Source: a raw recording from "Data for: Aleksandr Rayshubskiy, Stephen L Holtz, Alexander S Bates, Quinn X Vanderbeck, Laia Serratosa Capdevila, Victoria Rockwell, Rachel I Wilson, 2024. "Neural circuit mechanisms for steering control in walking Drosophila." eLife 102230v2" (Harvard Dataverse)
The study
The paper concerns neural circuits that control steering in walking Drosophila. This deposit holds 177 two-photon trials of the central complex, from four experimental and four control flies. File labels suggest the aim was to activate P-EN1 neurons with puffs (presumably ATP, acting on the P2X2 channel) while imaging E-PG compass neurons; controls lack the P-EN1 driver. All of this is inferred.

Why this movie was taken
It is one trial of many, experimental fly 23, trial 10, not chosen for its content. The fly is alive, inferred to be tethered on a ball. Top: green is channel 1 (inferred GCaMP6f, brighter when calcium rises), magenta the red detector (source unknown). Bottom: green dF/F of the same field, black-red-yellow-white for 0 to 2.7; F is each pixel's 20th percentile. 250 frames, 0.2421 s each, 0 to 60.5 s. Inferred puffs at 7.5, 15.7, 28.2, 42.9 and 53.8 s (unlabelled rig channel); dose and site unknown. Each frame averages 3 volumes of 16 planes, so depths overlap. Smoothed, no motion correction: brain movement can change dF/F. Neuropil, orientation and scale are not given; walking is not shown.

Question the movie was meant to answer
Does the green signal change in level or position during the trial, and is any change related in time to the puffs?

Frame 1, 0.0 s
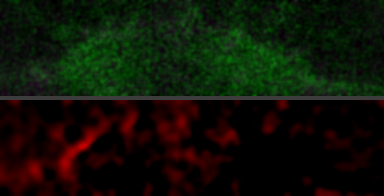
The cells in view are probably E-PG neurons, the compass cells of the fly's central complex. In other work, they carry heading as a single local bump of activity in the ring-shaped ellipsoid body and send it to the protocerebral bridge, where each half of the bridge receives a copy. P-EN neurons pair that heading with turning signals from one side of the bridge and project back to the ellipsoid body with an offset, so their excitation of E-PG cells can push the bump around as the fly turns (PMC5440168). If the puffs deliver ATP onto P2X2-expressing P-EN1 cells, cation entry should depolarise them, and this trial asks whether the compass bump then moves or changes strength.

The first inferred puff is 7.5 s away, so this is spontaneous activity. GCaMP fluorescence fills two broad lobes joined as an arch around a dimmer middle. That suits the ellipsoid body ring seen around its hollow centre with its lower part cut off by the field, and a similar view of another fly in this set shows a nearly complete ring; the identity is still an inference. Calcium is low: dF/F is weak and patchy, strongest in an oblique strip along the outer flank of one lobe and almost absent from much of the other. The strip could be a modestly active group of E-PG processes, but it follows the lobe's edge, where slight brain movement would also raise dF/F. No clear bump can be identified yet.

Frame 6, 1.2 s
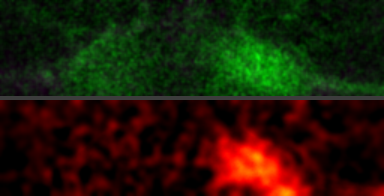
E-PG processes in one lobe have begun a strong spontaneous calcium rise, more than six seconds before the first inferred puff, so ATP is not driving it. Both lobes stay dim until 0.7 s. By 1.0 s GCaMP brightens in the lobe that was nearly silent at the start, and by 1.2 s its core dF/F is about 1.3. This climb over two frames fits a burst of firing reported by GCaMP6f. The rise fills the lobe's interior while the opposite lobe stays low, which brain movement would not easily produce.

The cause is probably the compass bump strengthening or arriving here, perhaps with a turn, but walking is not shown. A one-sided rise is what the ellipsoid body should give, because the bump appears there once, whereas the bridge should carry a copy in each half (PMC5440168). The lobes are therefore best read as two flanks of one ring. The earlier oblique strip kept hugging the lobe's edge, then faded, so slight movement is its likelier cause.

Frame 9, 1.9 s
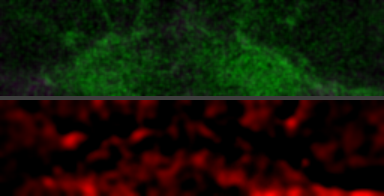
The E-PG processes in the active lobe have fallen quiet again, so the spontaneous event was a transient lasting about a second, not a sustained bump. Their GCaMP signal falls most steeply straight after the 1.2 s peak: dF/F in the lobe's core drops by roughly half within a frame, then declines until little stands out from background at 1.9 s. A fall that fast is close to GCaMP6f's own decay in other work, so firing probably dropped sharply soon after the peak.

The opposite lobe shows no comparable rise, only a weak increase low down, so the activity did not visibly cross over. The bump may have weakened, as can happen when flies stand still, or moved to wedges outside the view; walking data would help decide. Remaining dF/F lies mostly along the lower border and on small spots, while a dark band follows the lobes' upper margins, suggesting slight brain movement. This shift may have exaggerated the later part of the fall.

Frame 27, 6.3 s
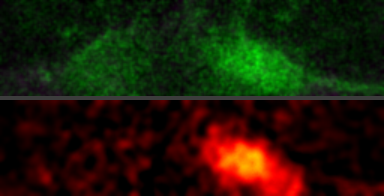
E-PG processes in what appears to be the same lobe have fired again, more strongly, still about 1.2 s before the first inferred puff. Both lobes stayed quiet from 2.7 to 5.6 s; the thin dF/F lines along their margins near 4.9 s are probably slight brain movement. By 6.3 s, GCaMP had brightened across much of this lobe, with core dF/F of roughly 1.5 to 2, so calcium rose within 0.7 s while the opposite lobe stayed at baseline. The interior filled and the other lobe stayed put, so movement cannot easily explain the rise.

The likeliest cause is renewed excitation of these cells, perhaps as the compass bump returns or strengthens, possibly during a turn. No activity visibly travelled in from the other lobe, so bump movement remains a guess. Repeated bursts in one lobe mean the circuit is already fluctuating, and a rise after the puff will need to exceed or outlast these events to suggest P-EN1 drive.

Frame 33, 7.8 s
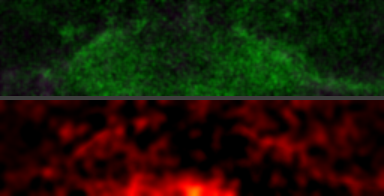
The burst in the active lobe was ending before the puff, and E-PG activity then appeared at a new site as the puff arrived. GCaMP peaked in the lobe at 6.6 to 6.8 s, with core dF/F above roughly 2, and a thin process leaving its upper edge brightened too, as expected if the same neurites filled with calcium. The signal had halved by 7.3 s, before the puff, was about 0.6 at 7.5 s and reached baseline by 7.8 s, so ATP did not start this decline.

By 7.8 s, calcium had risen along the lower border between the lobes, its brightest part near 1.5. The rise was first detectable at 7.5 s, in a frame collected during the quarter second from the puff onward, so nothing shows that it began earlier. Puff-driven P-EN1 excitation fits, since P2X2 opens quickly and P-EN activation excites E-PG cells in other work (PMC5440168), but a bump already leaving the lobe fits as well. No signal visibly crossed the gap between the sites. The new patch is cut off by the field edge, where brain movement could add to it, so whether it lasts and spreads matters.

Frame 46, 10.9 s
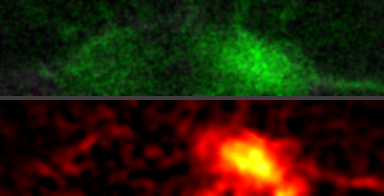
E-PG processes in what appears to be the same lobe as before have burst again, about 3.4 s after the inferred puff. Calcium at the lower border held near its 7.8 s level until 8.5 s, roughly halved by 9.0 s, and then lingered weakly until the lobe fired. A thin process curving over the lobe's outer margin also brightened, peaking near 8.5 s while the lobe's interior was silent. Movement does not account for it, because the margin of the opposite lobe did not match it; it may be another E-PG branch or another depth of the same ring. The puff-linked response, if it is one, was therefore neither confined to the patch nor as brief as a single burst.

The lobe's interior stayed quiet until 10.4 s, when thin dF/F lines along both lobes' margins suggest slight brain movement. By 10.9 s its core had passed 2, while the opposite lobe stayed low; GCaMP fluorescence filled the interior, so these cells probably fired strongly.

P2X2 opens within milliseconds, so this delay argues against direct P-EN1 drive, though a later turn or lingering ATP could contribute. The burst roughly matches the pre-puff one in strength and place, so a recurring compass bump is the simpler guess.

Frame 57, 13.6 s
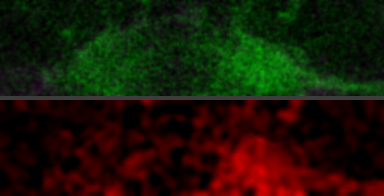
The E-PG processes in the active lobe held strong activity for about two seconds, then fell quiet. Core dF/F climbed from about 2 to the top of the scale by 11.4 s and stayed near it until 12.6 s, with only a slight dip at 11.9 s. GCaMP6f decays too fast for one brief burst to hold calcium up that long, so firing was probably sustained. The neurites leaving the lobe's upper and outer edges brightened and dimmed with it, as expected if calcium rose along the same cells.

The end was a taper rather than a cut-off: dF/F fell by about 40% between 12.6 and 13.1 s, to about 1 at 13.4 s and about 0.6 at 13.6 s. That is slower than GCaMP6f alone should decay, so excitation probably waned over about a second. The opposite lobe stayed low, and no activity visibly moved into it.

This burst outlasted and exceeded the pre-puff one, so my earlier "roughly matches" was premature. Its late onset still favours a returning bump over direct P-EN1 drive, though delayed ATP effects remain possible.

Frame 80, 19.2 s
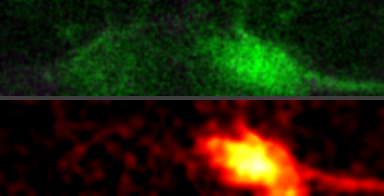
Calcium in the E-PG processes has repeated the sequence seen after the first inferred puff: a brief rise between the lobes, then a strong burst in the usual lobe. The lobe was silent by 15.6 s, just before the second puff. From about 16.0 s calcium rose along the lower border, first on the side of the usually quiet lobe, and by 16.5 s it was concentrated between the lobes. Meanwhile the lobe's already low fluorescence fell by roughly a quarter further. In other work, global inhibition keeps activity low away from the bump (PMC10353971), so a jump to a new position could explain both.

By 17.3 s the patch had weakened and weak dF/F spanned the border and the lobe's interior, consistent with activity shifting toward the lobe, though no continuous travel is resolved. The lobe passed 1.5 by 17.7 s, about 2 s after the puff, and neared the scale's top at 19.2 s, its outer neurite filling too.

This repetition strengthens the link between puff and patch. I earlier treated the late burst as probably unrelated; it may instead be a rebound or a return of the bump, perhaps with a corrective turn. Spontaneous bursts still keep chance possible.

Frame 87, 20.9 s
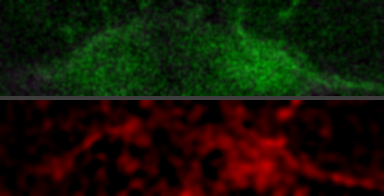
The E-PG processes in the active lobe sustained their burst for another 0.7 s, then lost most of their calcium. Core dF/F stayed around 2 or above until 19.9 s, although the flank facing the other lobe had weakened by 19.7 s. It then fell to below 1 by 20.4 s and was only weakly raised by 20.9 s, with the outer neurite fading too. Firing therefore probably stopped abruptly, faster than after the first post-puff burst.

The opposite lobe did not take over and the lower-border patch did not return, so any bump either collapsed or left the view. Bright streaks along both lobes' upper margins at 20.7 s are probably slight brain movement, not renewed firing.

Both post-puff bursts stayed above 1.5 for about two and a half seconds, but reached that level about 3.4 and 2 s after their puffs. That similarity in duration could reflect the network's own dynamics, perhaps a returning bump, while the variable delay argues against direct P-EN1 drive.

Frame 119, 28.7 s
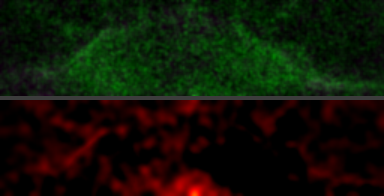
E-PG calcium has risen at the lower border between the lobes for a third time. The patch was absent at 27.5 s, only faint at 28.4 s and just above 1 at its brightest by 28.7 s, so it began within about half a second of the third inferred puff, with a weaker flank toward the usually quiet lobe. Three such rises at one site, each within about a second of a puff, make chance less likely and fit fast P-EN1 excitation of these cells. Control flies are needed to exclude a puff artefact.

The usual lobe's interior had already been silent since about 25.2 s, so the puff did not start that silence. Even so, its fluorescence dropped by about a fifth further as the patch appeared. That extra fall, also seen after the second puff, fits inhibition of the old site during a bump jump.

Before this, the lobe made only modest spontaneous rises: core dF/F reached about 0.7 at 21.6 s and 1 at 23.1 s, then idled near 0.5 until 24.5 s. No patch accompanied them. Displaced margins at 26.0 s point to brain movement, so edge signals there say little about firing.

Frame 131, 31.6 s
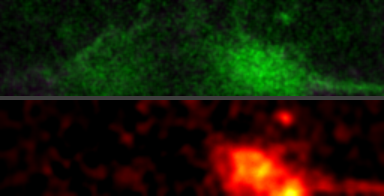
The E-PG processes at the lower border have now given a longer response, and activity then returned to the usual lobe, completing the patch-then-burst sequence for a third time. The patch's dF/F climbed to the top of the scale by 29.6 s, about 1.4 s after the inferred puff, while the lobe's interior stayed silent. The brain shifted upward by roughly a tenth of the lobe's height at 29.4 to 29.9 s; allowing for that shift about halves the patch's rise and leaves its peak close to the first one. It faded by 31.1 s. Sustained P-EN1 drive or lingering ATP could explain the slow time course.

The thin process over the lobe's outer margin also lit up. It was already bright at 29.2 s, before the large shift, and stayed bright to 31.1 s while the opposite margin faded, so it probably reports calcium, as after the first puff.

As the patch waned, weak dF/F spanned the border at 30.6 s, sat between the two sites at 30.9 s, and filled the lobe from 31.1 s, reaching nearly 2 at its brightest by 31.6 s. This stepwise handover favours a bump displaced by the puff and then returning over independent bursts. It rests on about two frames, and the return could reflect network recovery or a corrective turn.

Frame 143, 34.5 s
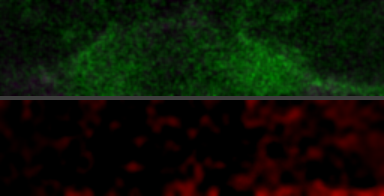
The E-PG processes in the usual lobe finished their third post-puff burst and fell silent, with no new puff to account for the change. Core dF/F rose from about 2 to near the top of the scale by 32.1 s, held there at 32.6 s, then dropped to roughly 1 by 33.0 s. The outer neurite stayed bright through the plateau and dimmed with the lobe. A fall of more than half in under 0.5 s suggests that firing nearly stopped; the weaker tail, near baseline by 34.5 s, probably includes indicator decay and some residual activity.

The opposite lobe remained low and the central patch did not return, so the activity either collapsed or left the view. The remaining calcium at 33.5 s was strongest at the lobe's lower border, which could hint at an exit beyond the imaged region. The thin edge signal at 34.5 s is more likely slight brain movement.

This burst built up about 3 s after its puff, again suggesting delayed network dynamics rather than direct P-EN1 drive. It stayed above 1.5 for only a little over a second, about half as long as the earlier two, so burst duration is not fixed.

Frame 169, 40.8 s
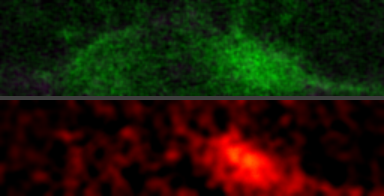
The E-PG processes in the usual lobe are firing again after about four quiet seconds, 12.6 s after the third puff and 2.1 s before the fourth, so direct ATP drive is unlikely. Core dF/F was low at 38.6 s, passed about 0.5 by 39.8 s and reached roughly 1.4 by 40.8 s. GCaMP brightened through the lobe's interior without the lobe moving, which points to calcium. The climb is slower than the pre-puff burst at 6.3 s, suggesting firing that built up gradually, perhaps as the compass bump strengthened or drifted in during a slow turn. A weak rise low in the lobe at 36.7 s had faded by 37.7 s.

No central patch preceded this burst, and the opposite lobe shows only faint, patchy signal. The lobe therefore does not need a puff or a patch to become active, which weakens the case that its post-puff bursts are puff-triggered; the patch remains the more puff-linked response. The fourth puff will now meet an active lobe, making any suppression easier to see.

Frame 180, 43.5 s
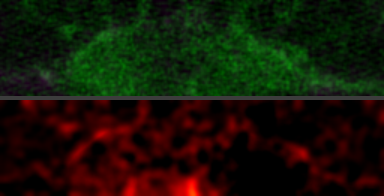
The E-PG bump was already moving and weakening in the usual lobe when the fourth inferred puff arrived; after the puff the lobe fell silent and activity appeared at the lower border. The lobe had fired for about two seconds, its brightest part peaking near 1.8 at 42.3 s. By 42.8 s, before the puff, the core had lost about a quarter of its dF/F and the focus had slid toward the midline by over a quarter of the lobe's width, while the lobe's outline stayed put. This looks like a bump drifting along the ring, perhaps with a turn. The frame at 43.0 s spans the puff and still shows a strong focus on the inner side.

The signal then collapsed: by 43.5 s the lobe's interior was at the bottom of the scale and the border patch exceeded 1, with a weaker spot toward the opposite lobe. P-EN1 drive at the new site, with inhibition silencing the old one, could explain this switch, and no calcium was seen crossing between the sites. In other work the bump either flows or jumps, jumping more often over larger distances when a visual cue moves (PMC10353971). Because the decline had begun on its own, the patch is better evidence of a puff effect than the silencing. A fourth puff-linked patch further weakens chance, but not a puff artefact.

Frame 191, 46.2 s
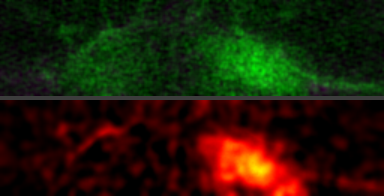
The E-PG processes in the usual lobe have resumed firing about 3.3 s after the fourth puff, completing the patch-then-burst sequence a fourth time. The border patch widened along the lower edge at 44.0 s, still just above 1, while the lobe's interior stayed silent; it then waned and was near baseline by 45.2 s. GCaMP brightened faintly in the lobe at 45.7 s, and by 46.2 s its core reached about 1.8. That climb within half a second, with the opposite lobe quiet, fits a sudden strong burst.

Because this lobe was still active as the puff arrived, the sequence resembles an interruption and recovery, as expected if P-EN1 drive displaces the bump and the network, or a corrective turn, later restores it. The drift and decline that began before the puff make that reading less secure. Roughly half a second or more also passed with neither site clearly active, so this trial gives less support to the smooth handover I favoured at 31.6 s. The bump may instead have collapsed and reformed, or passed outside the view.

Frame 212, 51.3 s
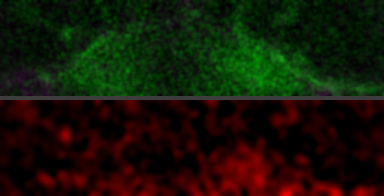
The E-PG processes in the usual lobe sustained their longest burst so far, then wound down gradually without a puff. Core dF/F climbed from about 1.8 to the top of the scale by 46.7 s and stayed near it at 47.9 s. It then settled around 2 at 48.6 and 49.6 s, before falling to about 1 at 50.5 s and 0.5 or less at 51.3 s. The neurites leaving the lobe's upper and outer edges brightened and faded with it, while the opposite lobe's interior stayed low, supporting real calcium entry in the same cells.

The stepped decline is slower than GCaMP6f decay alone, so firing probably tapered, perhaps as the bump weakened or drifted out of view; no new site took over. The lobe stayed above 1.5 for about four seconds, against a little over one second after the third puff, so the similar burst durations I noted at 20.9 s do not hold generally, and stereotyped network timing is less likely. The fifth puff, 2.5 s away, may now meet a nearly quiet lobe.

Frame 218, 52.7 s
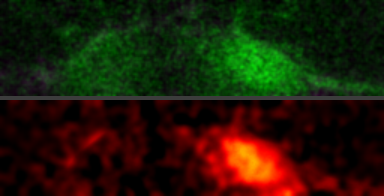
The E-PG processes in the usual lobe have re-ignited without a puff, about a second before the fifth is due, so ATP from that puff cannot be the cause. Calcium never fully cleared after the long burst: core dF/F idled near 0.5 until 51.8 s, then reached about 1 at 52.0 s and roughly 1.6 by 52.7 s. The lobe's interior brightened while its outline and the opposite lobe stayed put, so this is renewed firing rather than brain movement.

The residual activity suggests that the compass bump weakened or sat partly outside the view, then strengthened or drifted back, perhaps with a turn. The signal grew in the lobe's core from the start, with no sign of entry from one edge, which favours strengthening in place. No border patch preceded the rise, again separating these bursts from the puff-linked patch. My expectation that the fifth puff would meet a nearly quiet lobe now looks wrong; it may again test interruption of ongoing activity.

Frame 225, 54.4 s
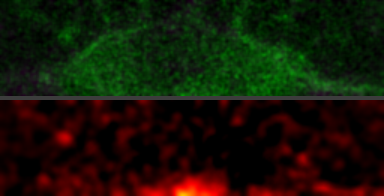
The E-PG processes in the usual lobe fell silent around the fifth inferred puff and the lower-border site lit up, again replacing an ongoing burst. The lobe's core dF/F peaked above 2 at 53.2 s and was still near 1.8 at 53.5 s. By 53.7 s, in a frame that ended just before the puff, it had dropped to about 1.4, a third below its peak, so the decline began without ATP. It reached about 1 at 53.9 s, 0.5 at 54.2 s and the bottom of the scale at 54.4 s. A dark band above the lobe at 53.9 s shows that the brain shifted briefly as the puff arrived, which may distort that one frame.

The border patch was faint at 54.2 s and neared 2 by 54.4 s, 0.6 s after the puff, while the lobes held their place. Five patches after five puffs make chance unlikely. P-EN1 excitation there remains the likeliest explanation for the patch, and inhibition may have completed the lobe's silencing, but it did not start it. Movement near the puff keeps an artefact or sensory reaction possible until controls are compared.

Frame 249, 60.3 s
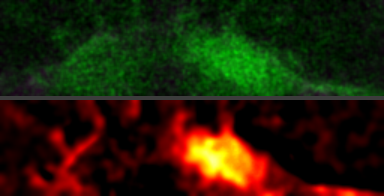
The E-PG processes answered the fifth puff with a weaker, less orderly recovery, and only later burst strongly. As the border patch waned to about 1 at 55.4 s, the thin process over the lobe's outer margin was bright, as after the first and third puffs, and faint calcium spread along the border toward the usual lobe, whose lower part neared 1 at 56.4 s, 2.6 s after the puff. That lobe then faded while the usually quiet one rose low down to about 0.9 at 57.3 s. The bump may have wandered between sites, but these steps are too sparse to show travel.

By 60.3 s the usual lobe exceeded 2, its outer neurite filling too. The brain shifted at 59.3 and again at 60.3 s, but that shift explains only about a quarter of the burst's displacement toward the midline. The bump therefore probably lies about a third of the lobe's width closer to the midline than usual, on a different group of E-PG processes.

A strong burst 6.5 s after the puff breaks the 2 to 3.5 s pattern, so the return looks network- or behaviour-driven. Across this trial, the early border patch is the consistent puff-linked response; whether P-EN1 cells cause it depends on the controls.

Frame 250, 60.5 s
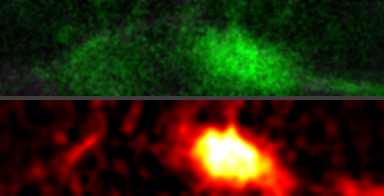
The E-PG processes in the usual lobe are still gaining calcium as the trial ends, 6.7 s after the fifth puff, so firing probably continues or intensifies. Core dF/F climbed from about 2 to at least 2.7, the top of the scale, within one frame, and GCaMP brightened through the interior while the opposite lobe stayed low.

The dark band along the lobe's outer flank has gone, because the brain shifted partly back. With that shift allowed for, the focus still moved outward by more than a tenth of the lobe's width, yet remains nearer the midline than in most earlier bursts. A bump sliding outward along the ring while it strengthens fits this, though two frames are thin evidence. The outer neurite kept brightening with the lobe once the shift is allowed for, consistent with calcium rising along the same cells.

No border patch accompanies the burst, so a strengthening compass bump remains a better guess than direct P-EN1 drive. Its peak and duration lie beyond the recording.

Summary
E-PG neurons probably carry the fly's heading as a local bump of calcium activity, here most likely in the ellipsoid body ring, whose lower part lies outside the field. In other work, P-EN cells shift this bump during turns (PMC5440168), so ATP acting on P2X2 in P-EN1 cells should displace it. In this trial, one lobe burst repeatedly while the opposite lobe stayed mostly low. It fired without a puff at 1.0–1.2, 6.3–6.8, 40.8–42.3 and 52.0–53.5 s, so its bursts do not need ATP. Around each inferred puff, a patch at the lower border between the lobes became active (7.8, 16.5, 28.7, 43.5 and 54.4 s), while the usual lobe was quiet or falling silent. A thin process over the lobe's outer margin also lit after the first, third and fifth puffs. The patch then faded and the lobe burst strongly, exceeding a dF/F of 1.5 by 10.9, 17.7, 31.6 and 46.2 s. After the fifth puff, recovery was weak and scattered until a strong burst at 60.3–60.5 s, nearer the midline than usual. The likeliest reading is a displaced bump that later returns or re-forms. A stepwise handover was glimpsed only after the third puff (30.6–31.1 s).

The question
Partly answered. The GCaMP signal clearly changes in level and position, beyond what brain movement explains. The lower-border patch is related in time to the puffs: it appeared within a second of all five (7.8, 16.5, 28.7, 43.5 and 54.4 s) and without a lobe burst at no other time. Randomly shifted puff times matched its mean rise in about 1 of 100 cases. The lobe's silencing is weaker evidence, because its decline had begun before the puff at 7.5, 42.9 and 53.8 s, and it was already silent at 15.7 and 28.2 s. Lobe bursts are loosely linked, with post-puff delays of about 2 to 6.5 s. Lower-border activity also followed most puffs in another trial of this fly, and the three checked in two other experimental flies. One control fly showed smaller lower-border activity after a few of ten pulses, with no reliable average response. That leans toward P-EN1 causation, but one control with an unknown dose and a different field cannot settle it.

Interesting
1. The patch and the lobe were rarely strongly active together, and the silent lobe's fluorescence dipped to its lowest just after puffs, even after the second and third, when it was already quiet. Inhibition within the compass network could enforce one bump. Confidence is moderate for the alternation, low for the mechanism. Motion-corrected imaging of the whole ring, with inhibitory ring or Δ7 neurons silenced, would test it.

2. The lobe passed 1.5 about 2–3.5 s after four puffs, but only after about 6.5 s following the fifth. This could reflect a corrective turn, network recovery or ATP clearance. Confidence is moderate for the delay, low for its cause. Aligning ball rotation and visual cues to each return, and varying ATP dose, would separate these.

3. The bump moved within the lobe: it slid toward the midline by over a quarter of the lobe's width at 42.0–42.8 s, before the fourth puff, and outward at 60.3–60.5 s. A drifting bump during a turn would do this, so some changes near puffs may be behaviour. Confidence is moderate for the movement, low for its cause. Walking records and puffs timed to a stationary bump would test it.

